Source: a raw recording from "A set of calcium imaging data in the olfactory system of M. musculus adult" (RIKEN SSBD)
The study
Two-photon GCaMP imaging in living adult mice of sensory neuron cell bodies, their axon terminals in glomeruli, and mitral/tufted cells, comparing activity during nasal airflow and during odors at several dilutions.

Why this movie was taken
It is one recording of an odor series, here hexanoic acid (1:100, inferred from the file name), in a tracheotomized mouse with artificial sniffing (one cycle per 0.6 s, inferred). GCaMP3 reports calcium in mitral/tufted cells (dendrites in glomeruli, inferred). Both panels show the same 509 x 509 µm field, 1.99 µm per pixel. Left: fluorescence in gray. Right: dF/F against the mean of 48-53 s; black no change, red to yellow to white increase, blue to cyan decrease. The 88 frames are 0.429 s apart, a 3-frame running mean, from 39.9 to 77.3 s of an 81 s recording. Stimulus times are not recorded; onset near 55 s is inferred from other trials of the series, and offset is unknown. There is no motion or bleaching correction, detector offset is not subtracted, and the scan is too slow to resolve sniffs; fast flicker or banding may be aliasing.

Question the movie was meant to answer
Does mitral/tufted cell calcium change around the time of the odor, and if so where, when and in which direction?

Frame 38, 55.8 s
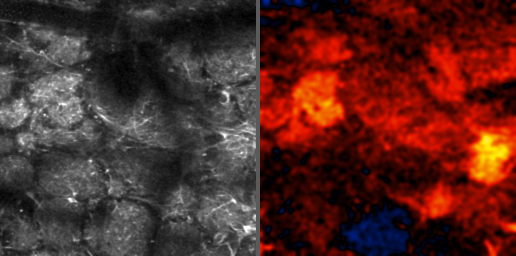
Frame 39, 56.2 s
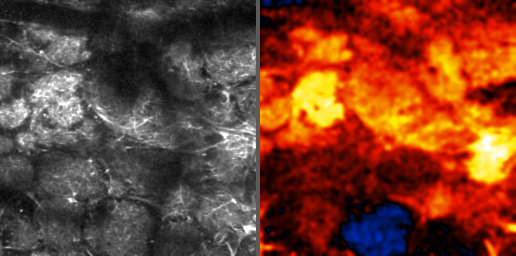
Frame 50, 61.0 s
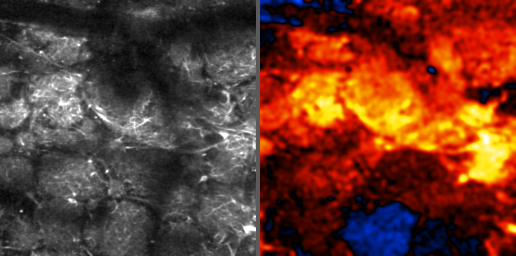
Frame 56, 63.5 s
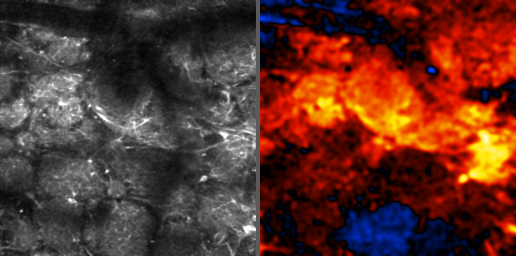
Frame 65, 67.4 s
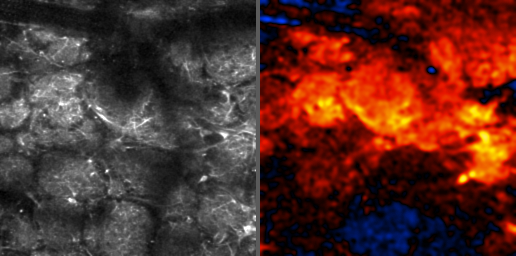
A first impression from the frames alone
A soma-sized element loses calcium slowly while everything around it is excited. At 55.8 s this spot is a dark hole in the rising tuft signal. It is below reference by 58.8 s, deepens until about 62-63 s, holds through the plateau, and fades within about 1-3 s of the collapse at 68.3 s. The notes do not mention it. Its small size and duration matched to the response suggest a single tufted or juxtaglomerular cell held silent by interneurons while the adjacent tuft is driven, so suppression here would be cell-specific. The slow deepening over several seconds also fits a small vessel crossing the plane and dilating, or a bright cell shifting out of focus. Size, timing and sign are seen; cell identity and inhibition are inferred.

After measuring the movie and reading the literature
One bright spot dims while its neighbours brighten
In three of three recordings of one odor in the same patch of one mouse's olfactory bulb, a single small bright cell-like spot beside an excited glomerulus lost 17-40% of its raw signal late in the response and about 40% just after it, most simply an odor-inhibited neuron of a kind already described, although a local focus shift was not ruled out.

Tests that would settle this could not be run: no z-stack, blank, other odor or receptor block. The claim concerns one element in one field, seen in 3 of 3 movies of hexanoic acid.

While most of the field brightens, one compact ovoid beside the excited elongated glomerulus dims. It is bright before the odor, about 6 x 8 um, so it is labelled tissue and not a vessel. At onset it rises 17% as its surround rises 114%, plausibly spill-in. It then falls below reference: -40% in the plateau of the main movie, -20% and -26% in the repeats. Just after the collapse it is -44, -41 and -39%. In main the surround is by then back at -3%, and in _4 it is still +18%; in _6 the surround is itself at -23%, so that movie's late value is partly a general undershoot.

The evidence is uneven. Against all pre-odor frames the plateau dip is z -8.8, -2.6 and -3.4. Among 135 bright blobs it ranks 1st in all three movies for raw loss after the collapse, but 1st, 12th and 4th in the plateau, and 3rd to 7th by local contrast. The blobs ahead in raw plateau loss mostly lie in the suppressed lower glomerulus, which serves as the positive control.

Processing could not have made it. The dip is in the gray panel without dF/F division. The 3-frame mean blurs about 1.3 s, less than the dip, and smooths onset timing. Spatial smoothing mixes in surround light, which hides dimming while the surround is bright. Unsubtracted detector offset makes percentages approximate, and the excerpt stops at 77.3 s, so full recovery is unseen. Lateral shifts of half a pixel would cost at most 6%. A local axial shift remains possible: the fitted centre moves up to 0.5 px and nearby structure changes slightly.

The best reading is an active neuron, or a neurite of one, whose activity falls during the odor. Its pre-odor fluctuation is the highest of 135 blobs in two movies, but only 40th in main. Cause, cell type and soma identity are untested.

This is ordinary in kind. PMC3578271 describes continuously active juxtaglomerular neurons inhibited by odor, with slow onset and often rapid return; suppression under artificial inhalation and opposite-sign sister cells are also known. What is left is location: such cells were found near inhibited glomeruli, and here the large suppressed glomerulus is about 275 um away in plane. That matters only if the cell belongs to the excited glomerulus beside it, which co-fluctuation did not show. The record is silent and the source paper was not found.

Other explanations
1. Local axial shift, about 15%. For: the fitted centre moves about 0.3-0.5 px in y. In the tissue 7-25 px around the spot, structure after the collapse correlates slightly less with baseline (r 0.91, 0.89, 0.93) than early pre-odor frames do (0.94, 0.96, 0.96), and remains changed late. Against: local structure is largely kept, so no large local focus change is seen; its contrast slope after collapse is 1.03, 0.76, 1.26, so only _6 shows a parallel loss; the spot recovers within seconds while the structural change does not. An axial shift confined to the spot cannot be excluded without a z-stack.

2. Lateral shift, below 2%. Field motion is at most 0.25 px; simulated shifts of 0.25 and 0.5 px cost at most 2.3% and 6.1% of the core signal.

3. Vessel crossing the plane or widening above, about 3%. Against: the object is bright and labelled at baseline; shading from above should darken neighbours (inference), and the nearest blobs, 30-32 um away, are +21 and +5%, -12 and -21%, +39 and +34% after the collapse, so _6 alone does not separate them clearly.

4. General post-response undershoot of the tissue. Contributes to the post-collapse value, above all in _6; many excited blobs fall 25-35% then. It does not explain the loss during the plateau.

5. Bleaching or slow drift, below 3% as the whole cause: explains part of the incomplete return, not the partial recovery.

6. Display, averaging or excerpting, below 2% (see full report).

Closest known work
PMC3578271 (opened; nearest): in vivo two-photon calcium imaging of mouse juxtaglomerular neurons. Same: an INHIBITED class with slow onset and often rapid return at offset; all 7 recorded were continuously active and reduced or stopped firing (median -88%). Differs: synthetic dyes, many cells. INHIBITED cells clustered around INHIBITED glomeruli and not around ON glomeruli; here the nearest glomerulus is excited and the large suppressed one is about 275 um away in plane. They report 3.3% of cells over 60 um from the principal glomerulus.

PMC6597857 (opened): artificial inhalation, GCaMP6f; suppression in 9% of mitral and 2% of superficial tufted cell-odor pairs, and sister somata with differing dynamics. Differs: inhalation-triggered averages, not a multi-second dip.

PMC5890244 (opened): sister M/T cells of one glomerulus, about a third excited and a third inhibited for most ligands. Differs: electrophysiology, awake mice.

PMC11908152 (opened): excited and suppressed M/T glomeruli in one field; glomeruli, not single cells.

PMC4219419 (opened), PMC3610170 (opened): the passages read held nothing closer.

Left as new: only one further example, beside an excited glomerulus, in one field.

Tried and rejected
Lateral motion as the cause: rejected by measured shifts and a shift simulation.
Axial shift: no z-stack; the local-structure proxy shows no large change but a small one, so it stays open.
Surround-subtraction artefact: rejected with raw core values.
'Unique in the field': rejected. First of 135 only for raw loss after the collapse; 12th and 4th at plateau in two movies, and 3rd-7th by local contrast.
Parent glomerulus by pre-odor co-fluctuation: inconclusive; link to the neighbouring tuft 0.23 against cross-trial nulls of 0.10-0.11, map SD 0.15, per movie 0.02, 0.32, 0.44.
The first time-course script stopped on a library argument after printing main-movie values and was rerun.

